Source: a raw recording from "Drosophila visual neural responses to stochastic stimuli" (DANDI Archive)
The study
The authors image neurons of the motion-detection circuit in the optic lobe of living Drosophila and alter ion channel expression in single cell types, to ask how the timing of inputs to the direction-selective T4 and T5 cells sets the speed tuning of motion detection.

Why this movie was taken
It is one of many recordings of Tm3 neurons, excitatory medulla inputs to T4, made during visual stimulation; this is a female control fly with no manipulation listed (Tm3_ArcLD). One two-photon fluorescence panel (930 nm excitation) shows ArcLight, a voltage indicator that dims slightly on depolarisation; such signals may be too small to see. The stimulus during this clip is not stored; horizontal stripes or uniform flicker are probably stray stimulus light. The clip is an excerpt (raw frames 8191-8970 of 10060), 4 raw frames averaged per frame: 195 frames, 0 to 59.69 s, timed at the stated 13 Hz (the series header says 3 Hz, taken as an error). Frames appear already motion-corrected, which can leave black margins and jumps; 102 raw frames were moved back. 1 px smoothing, fixed contrast, gamma 0.8, enlarged 2x; no bleaching correction. Scale not recorded; the picture may be rotated or mirrored.

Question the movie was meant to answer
How does the voltage signal of Tm3 neurons change over time during visual stimulation in a control fly?

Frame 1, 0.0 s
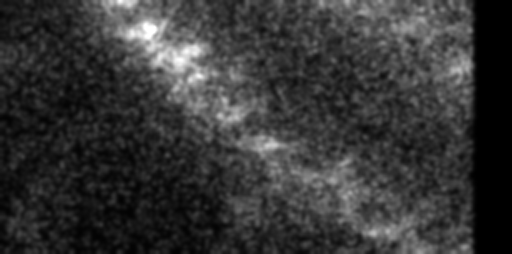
Tm3 neurons carry brightness increments through the fly's medulla. In other work, each Tm3 cell spreads wide branches in layers M1 and M5 [PMC5435463], where the lamina neuron L1, which releases glutamate and hyperpolarises to light, is a main input. Loss of that inhibition helps Tm3 depolarise to light, although glutamate- and GABA-gated chloride channels share the sign change across several synapses [PMC6845231]. Tm3 terminals in M9/M10 then release acetylcholine onto T4 dendrites, and the axon continues to the lobula. T4 compares this fast excitation with differently timed inputs from neighbouring columns, so the speed and shape of Tm3's voltage response help set which motion speeds T4 prefers. This control fly shows the unmanipulated time course, against which cells with altered channels can be judged.

Here ArcLight marks Tm3 membrane along an oblique band of separate patches, probably arbors within one medulla layer, plausibly the M9/M10 terminals. The patches need not be columns: Tm3 cells span several, and their M10 processes run between columns without matching single ones [PMC5435463]. The fainter, diffuse signal on the band's far side may be another layer of Tm3 arbors. The patches are strongest toward one end of the band, which more likely reflects indicator amount or focal depth than a voltage gradient. Because ArcLight dims only slightly on depolarisation and its resting brightness varies with expression, this frame fixes where the arbors lie but not whether the cells are resting or responding.

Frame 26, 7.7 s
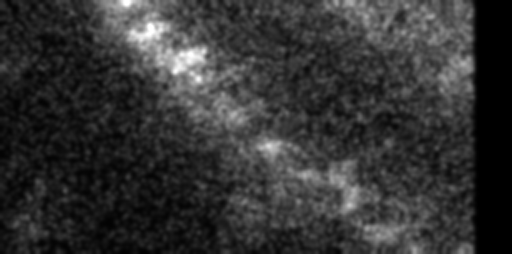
The Tm3 arbors hold still and keep their arrangement, with no brief voltage response that stands out. Over the first few seconds the band dims by about 3% and the diffuse layer beyond it by about 5%. A fall shared by both layers could be a slow change in voltage, but bleaching, laser power or focus would look the same, so it cannot be credited to the cells.

At about 1.2, 2.2, 2.5 and 5.2 s the separate patches blur into a smoother band, and at 3.7 s and again from 6.5 s they sharpen back into the same arrangement. Depolarisation should dim ArcLight within arbors that keep their shape. The scan border is smeared or doubled in the blurred frames, so several differently aligned raw frames were averaged there. The arbors also stay at the same distance from the border while the whole picture shifts, which shows that the alignment moved the picture and the brain did not move.

The patches' return supports reading them as fixed arbors. Any Tm3 response lasting a fraction of a second would have to be averaged over stimulus repeats.

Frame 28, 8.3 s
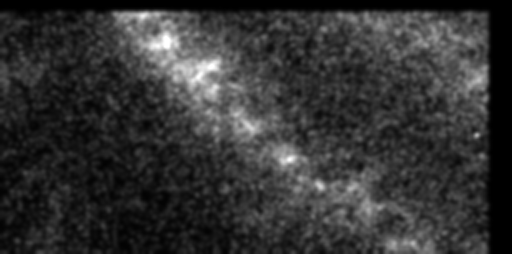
The Tm3 arbors hold their arrangement, and again no voltage response stands out. The patches keep almost the same distance from the edge of the scanned field while both shift together at 8.3 s, so the displacement comes from the alignment step and the brain itself stays still.

The patches are well separated throughout this short interval. By 8.3 s, some stronger arbors resolve into thin, angled strands, plausibly fine terminal branches, though photon noise limits detail this small in one frame. The arbors toward the fainter end are low in signal but hold their contrast and brightness within photon noise. Neighbouring Tm3 cells can differ in voltage if their columns see different light, but nothing here separates one arbor's brightness from its neighbours' beyond that noise.

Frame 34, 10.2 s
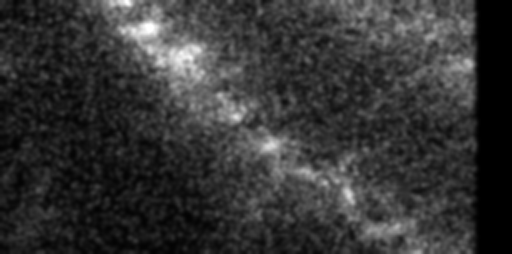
The Tm3 arbors again show no voltage response that can be separated from imaging changes. The patches soften into a more continuous band at 8.9 to 9.2 s, then separate again by 9.5 to 9.8 s in the same order. The borders of the scanned field are smeared in steps during the blur, so averaging of differently aligned raw frames explains it better than depolarisation.

At 10.2 s the arbors toward the fainter end are crisper than photon noise predicts, with a thin strand running between patches. Their contrast rises by about a third to almost a half, while their brightness rises only about 5 to 11%. Hyperpolarisation would brighten ArcLight, but it would not by itself sharpen an arbor's outline, so a brief improvement in focus or alignment is likelier. The strand may be a fine neurite or neighbouring terminals lying close together. The angled ridge in one stronger arbor keeps its contrast within photon noise in the sharp frames, which fits a fixed branch whose outline is redrawn by noise.

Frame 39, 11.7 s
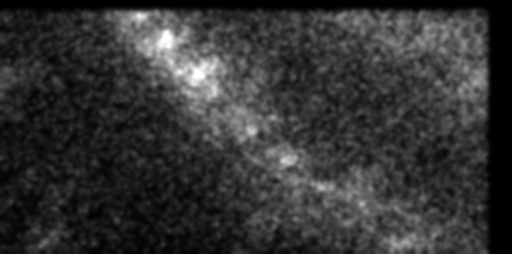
The Tm3 arbors again show no voltage response that can be told apart from imaging changes. The patches keep their order throughout. They soften at 10.5 s, sharpen at 10.8 to 11.1 s, smear into a smooth band at 11.4 s, then separate again by 11.7 s. The scan border is smeared at both 10.5 and 11.4 s, which supports mixing of differently aligned raw frames.

The arbors toward the fainter end change outline from frame to frame: the strand there is weak at 10.5 s, a compact, hooked patch lies there at 11.1 s, and only a thin, faint line remains at 11.7 s. In the sharp frames these swings are about the size expected from photon noise on so weak a signal, and the 10.5 s loss comes with the smeared border. Neither depolarisation nor reshaping of an arbor is needed to explain them. The strand may therefore persist between its clear appearances, as a fine neurite or closely spaced terminals would.

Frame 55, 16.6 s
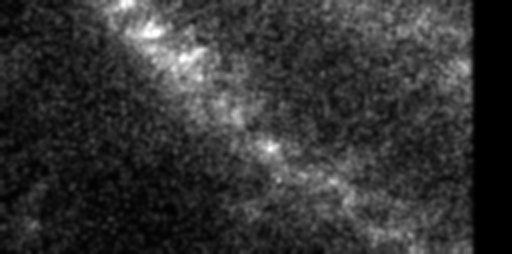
The Tm3 arbors stay in place and again show no voltage response that stands out. The patches merge strongly at 12.0 and 13.5 s and lose some contrast at 13.2 s. The scan border is smeared or doubled in each of these frames, so mixed alignments explain the dips better than a shared depolarisation. The patches separate again by 14.2 s in the same order and at nearly the same distance from the scan border, so the brain itself has hardly moved.

One of the stronger arbors now shows an oblique ridge that recurs at 14.2, 15.1, 15.7 and, more thinly, at 16.6 s, at a similar angle. A feature that returns in the same place is unlikely to be photon noise. It may be a terminal branch, or neighbouring branches lying close together. Its varying width and brightness are no larger than photon noise allows, and cannot be read as the cell's voltage.

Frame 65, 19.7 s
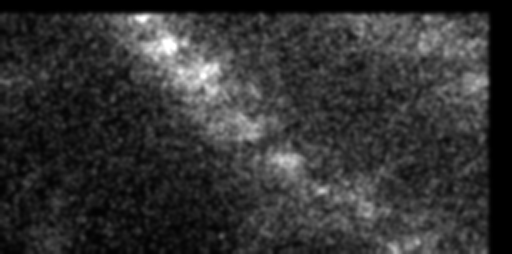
The Tm3 arbors keep their order and overall brightness, again with no voltage response larger than the flicker between neighbouring frames. They merge at 18.5 s while the scan border is smeared, so mixed alignments explain that loss of contrast. By 19.7 s they shift together with the scan border by almost the same amount, so the alignment step moved the picture and the brain stayed nearly still.

The oblique ridge in one stronger arbor returns at 17.5 and 18.2 s, but looks like two spots at 17.2 and 18.8 s and a broader, lobed patch at 19.7 s. A ridge with a separate small lobe beside it, sampled with photon noise, would give all these outlines, so there are probably two or more close branches or swellings there. Toward the fainter end, a thin line between patches reappears at 16.6 and more clearly at 17.5 s, which fits a fine neurite. The next arbor along from the ridge is compact at 17.2 s and diffuse at 18.2 s. Depolarisation would dim it without spreading its outline, so noise is likelier.

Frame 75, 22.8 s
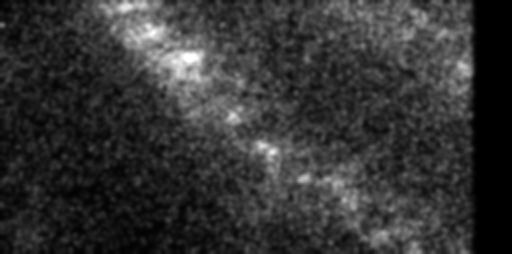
The Tm3 arbors keep their order and show no voltage response that stands out from imaging changes. They merge into a smooth band at 22.2 s, then separate again by 22.8 s. The scan border is doubled during that blur, so mixed alignments explain it better than a shared depolarisation. By 22.8 s the arbors and border have shifted by nearly the same amount, so the brain again stayed almost still.

The arbor beside the oblique ridge looks divided at 21.2 s and diffuse at 21.8 s, but a compact spot at 22.8 s matches its brighter edge at 19.7 s. This is probably a fixed swelling or dense branch within the arbor. Toward the fainter end, a small spot also returns in place, and a thin line joins its neighbours at 20.3 s, when the border is sharp. That modestly supports a fine neurite, though closely spaced terminals remain possible.

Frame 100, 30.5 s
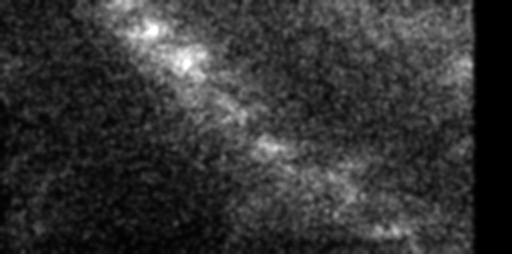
The Tm3 arbors keep their order and much the same brightness, again with no voltage response larger than the frame-to-frame flicker. They soften at 26.5 s and merge more fully at 27.1 and 29.2 s, then separate again at 28.0 and 30.5 s. The scan border is doubled in all three frames, faintly at 26.5 s and strongly at 27.1 and 29.2 s, so mixed alignments explain the loss of contrast better than a shared depolarisation or a focus change.

The arbor next to the ridged one looks like a short oblique streak at 25.2, 28.0 and 30.5 s, and the ridge itself returns at 28.0 s but is lobed at 25.2 s and rounded by 30.5 s. These changes are about as large as photon noise would make on fixed arbors, so they fit close branches that stay put rather than growth or voltage. Toward the fainter end, a thin line joins patches at 24.0 s. A small spot on it is faint at 30.5 s, but on so weak a signal that does not show that the neurite is broken.

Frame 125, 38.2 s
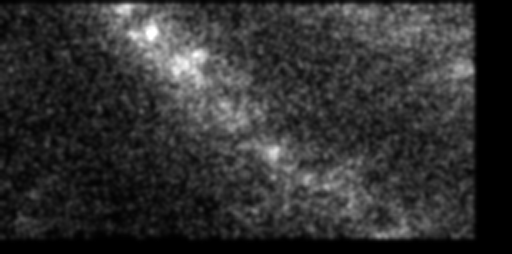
The Tm3 arbors keep their order, but the band is about 4% dimmer for roughly 2 s, from 35.4 to 37.2 s, before recovering by 38.8 s. The brightest arbors dim most, and the fainter layer beyond the band does not clearly follow. ArcLight would dim this way if Tm3 terminals depolarised together. The size is only at the edge of what chance gives in a trace this noisy, and the alignment jumps repeatedly then, so a slight focus change or noise remains at least as likely.

Loss of contrast is a separate matter. The patches merge at 33.2, 36.3 and 36.9 to 37.2 s, when the scan border is smeared or doubled, so mixed alignments explain the merging.

The ridged arbor forms a bright oblique strand at 31.7 s, then shows lobes at 32.9 and 38.2 s. The strand runs across the band at about 60 degrees rather than along it, as a process following the column axis through the layer might, although close branches or swellings remain possible. The next arbor inward is broad at 31.7 s, compact at 35.7 s and diffuse at 38.2 s, changes of the size photon noise gives, so they carry no sign of its voltage.

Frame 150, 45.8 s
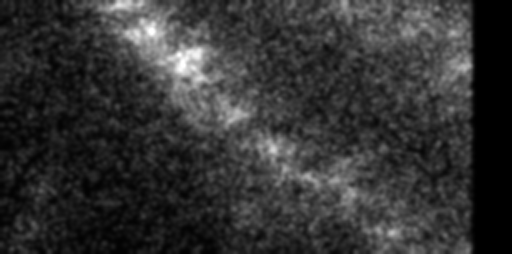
The Tm3 arbors keep their order and similar brightness, again without a voltage response clearly larger than the flicker between frames. The brain stays still. The dark strip beside the fainter end, present at 38.2 to 38.5 s and again at 43.1 to 44.6 s, marks rows lost when shifted raw frames were moved back. Measured from the other scan borders the arbors keep their place, so the strip hides part of the last arbor but does not show brain movement. The patches merge at 44.3 s, when the border is smeared by mixed alignments.

The ridged arbor forms a strand across the band at 39.4, 43.4 and 45.8 s, but is rounder at 40.6 s, fitting close branches seen through photon noise. The next arbor inward changes from a patch to a small spot to an oblique streak, which noise can also produce. Toward the fainter end, a thin line reaches a forked patch, clearest at 43.4 s and recognisable at 39.4, 44.6 and 45.8 s. Its recurrence strengthens the case for a fine, branching neurite, though overlapping terminals remain possible.

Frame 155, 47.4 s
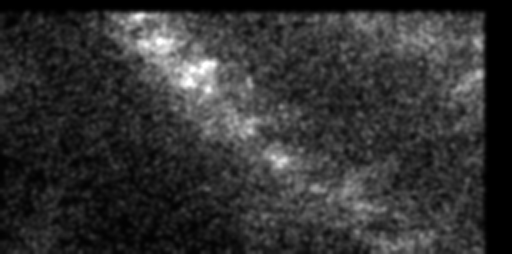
The Tm3 arbors keep their order and similar brightness, with no voltage response larger than the flicker between frames. At 46.8 s they and the scan border shift together by nearly the same amount, so here the alignment step moved the picture and the brain itself stayed almost still.

The ridged arbor is an oblique strand at 46.5 s, but at 46.8 s it has a short side extension, and by 47.4 s it resolves into three lobes. A ridge with a separate lobe beside it, drawn with photon noise, would give each of these outlines, which favours several close branches or swellings over a single process. The next arbor inward remains diffuse, while its neighbour beyond is compact and bright by 47.4 s. That brightening is only a few per cent and within the arbor's own flicker, so it is not evidence of local hyperpolarisation.

Toward the fainter end, the thin line and forked patch persist through 46.5 s, then look more broken. Their contrast stays within photon noise, so the apparent gap does not show that the neurite left focus or that the terminals are separate.

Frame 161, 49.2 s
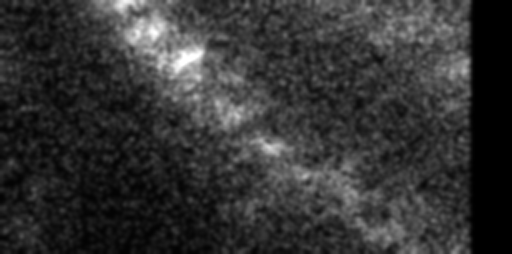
The Tm3 arbors keep their order and similar brightness, with no voltage response larger than the frame-to-frame flicker. They merge into a smoother band at 47.7 s and soften again at 48.6 s, both times while the scan border is smeared, so mixed alignments explain the lost contrast better than a shared depolarisation. By 49.2 s the arbors and the scan border have moved by nearly the same amount, so the brain stayed almost still.

The ridged arbor's lower lobe recurs beside the ridge at 48.6 and 48.9 s, before the oblique strand dominates at 49.2 s. This return supports at least two close branches or swellings, with photon noise deciding which stands out. The compact arbor further along becomes a short streak by 48.9 to 49.2 s, again a change noise can make in a single frame. Toward the fainter end, the thin line to the forked patch returns at 48.0 s and faintly at 49.2 s, modestly favouring a neurite over separate terminals.

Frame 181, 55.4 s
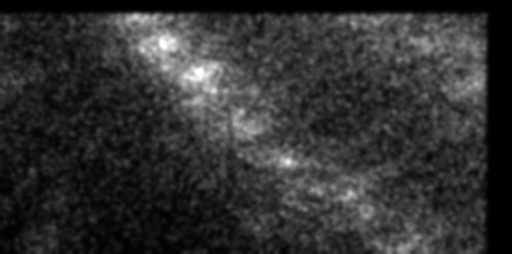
The Tm3 arbors keep their order and similar brightness, again with no voltage response larger than the flicker between frames. They merge strongly at 50.5, 52.9 and 53.5 s and more mildly at 51.4 s. The scan border is doubled in each of these frames, so mixed alignments explain the lost contrast better than a shared depolarisation. They separate again between the merges. By 55.4 s the arbors and border have moved by nearly the same amount, so the brain again stayed almost still.

The ridged arbor's strand gives way to lobes at 52.3 s, a hooked shape at 53.2 s and a rounder spot by 55.4 s, still fitting several close branches seen through photon noise. The next arbor inward is compact at 52.3 s, a rounded patch at 53.2 s and diffuse by 54.5 s, which noise also explains. Toward the fainter end, the thin line to the forked patch recurs at 50.2, 52.3 and 53.2 s. At 54.5 s the labelled membrane beyond the fork curves around a dark centre. Tm3 processes lying around an unlabelled structure, perhaps a column core, would look like this, so the fork may be where a process joins that ring.

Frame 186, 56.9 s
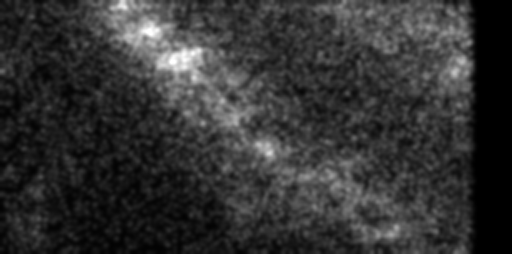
The Tm3 arbors keep their order and similar brightness, and no voltage response exceeds the flicker between frames. At 55.7 s they merge into a smooth band while the compact arbor splits into two spots, spaced much like the doubled scan borders. That is good evidence that two alignments of the same tissue were averaged, rather than the cells depolarising together. A milder merging at 56.6 s also comes with a doubled border. By 56.9 s the arbors have separated again and moved with the side border by a similar amount, so the brain probably moved little.

The ridged arbor is an oblique strand at 56.0 s, two lobes at 56.3 s and a broad, lobed patch at 56.9 s, again fitting close branches. Toward the fainter end, the thin line and forked patch recur at 56.3 and 56.6 s, supporting a fine neurite. In the diffuse region beyond the band, a brighter patch recurs at 56.0, 56.3 and 56.9 s, possibly a column's arbor in another Tm3 layer.

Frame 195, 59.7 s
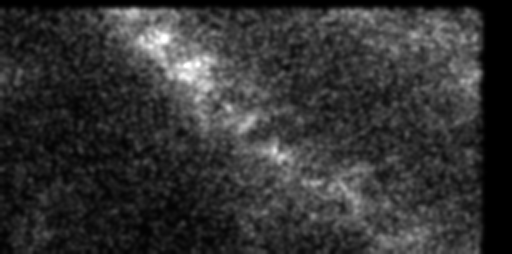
The Tm3 arbors end the clip in the same order and at similar brightness, with no voltage response larger than the flicker between frames. They merge into a smooth band at 59.1 s, when the scan border is doubled, so mixed alignments again explain the dip better than a shared depolarisation. By 59.7 s they have separated and moved with the border.

The ridged arbor is forked at 57.8 s, a strand with a lower lobe at 58.5 s and lobed at 59.7 s, fitting close branches. The next arbor inward ends as a short oblique streak, but photon noise alone can redraw an arbor this much in one frame, so the streak is weak evidence for a branch. Toward the fainter end, the line and forked patch recur at 58.5 and 59.7 s, favouring a fine neurite.

This does not show that Tm3 was silent. In other work its responses peak within roughly a tenth of a second, and ArcLight follows a voltage step over about 10 to 50 ms [PMC3842285], so averaging over about 0.3 s would blunt them. The time course needs stimulus-aligned averaging of each arbor's signal.

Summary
Tm3 neurons carry brightness increments through the medulla. In other work, light hyperpolarises their lamina input L1. Glutamate- and GABA-gated chloride channels share the sign change across several synapses [PMC6845231], Tm3 depolarises, and its terminals excite T4 dendrites in layer M10. T4 combines this input with differently timed signals, so Tm3's voltage kinetics help set speed tuning.

Here ArcLight marks a band of Tm3 arbors, probably terminals near M9/M10. They keep the same order from 0 to 59.7 s. The band dims by about 4% overall, mostly in the first few seconds. The arbors merge repeatedly (for example 12.0, 29.2, 36.3, 55.7 and 59.1 s), but the scan border is smeared or doubled then, so averaging differently aligned raw frames explains this better than shared depolarisation. The arbors keep nearly the same distance from the scan border throughout, so the brain stayed almost still. Changes in arbor outline between sharp frames are mostly no larger than photon noise, apart from brief sharpening at the fainter end at 10.2 s.

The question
The movie does not answer the question. The slow 4% dimming could be voltage, but bleaching, focus or laser drift would look the same, and other control flies also drift. A further dip of about 4% for some 2 s near 36 s is a possible shared depolarisation, but it lies at the edge of chance and coincides with alignment jumps. No regular response stands out. Averaged over the brighter part of the band, repeated 2 s dimmings of about 2% would probably have shown, whereas 1% would not. Briefer responses are blunted because each frame averages about 0.3 s, and the stimulus timing is missing. Tm3 may well have responded. Its time course would need the unaveraged recording, signals from each arbor, and averaging aligned to the stimulus.

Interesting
1. The band divides into patches that return in place (0.0, 30.5, 59.7 s). I am sure the arbors are fixed, but not that a patch is one column, since Tm3 processes in M10 do not match single columns [PMC5435463]. Sparse labelling with a column marker would test this.

2. When the sharp frames are averaged, thin, nearly parallel processes cross the dim zone between the band and the diffuse layer beyond it. One leads into the forked patch toward the fainter end, where membrane also rings a dark centre (seen at 54.5 s). The processes are probably Tm3 axons joining two arbor layers. The ring may be Tm3 processes around a column core, with low confidence. A high-resolution z-stack of single labelled cells, compared with the fly connectome, would decide.

3. The arbors are consistently brighter toward one end of the band. This could reflect denser membrane, uneven expression, or the layer tilting out of focus; a resting voltage gradient is less likely. I am sure of the pattern, not its cause. A z-stack with a co-expressed, voltage-insensitive membrane marker would separate focus and membrane amount from voltage.

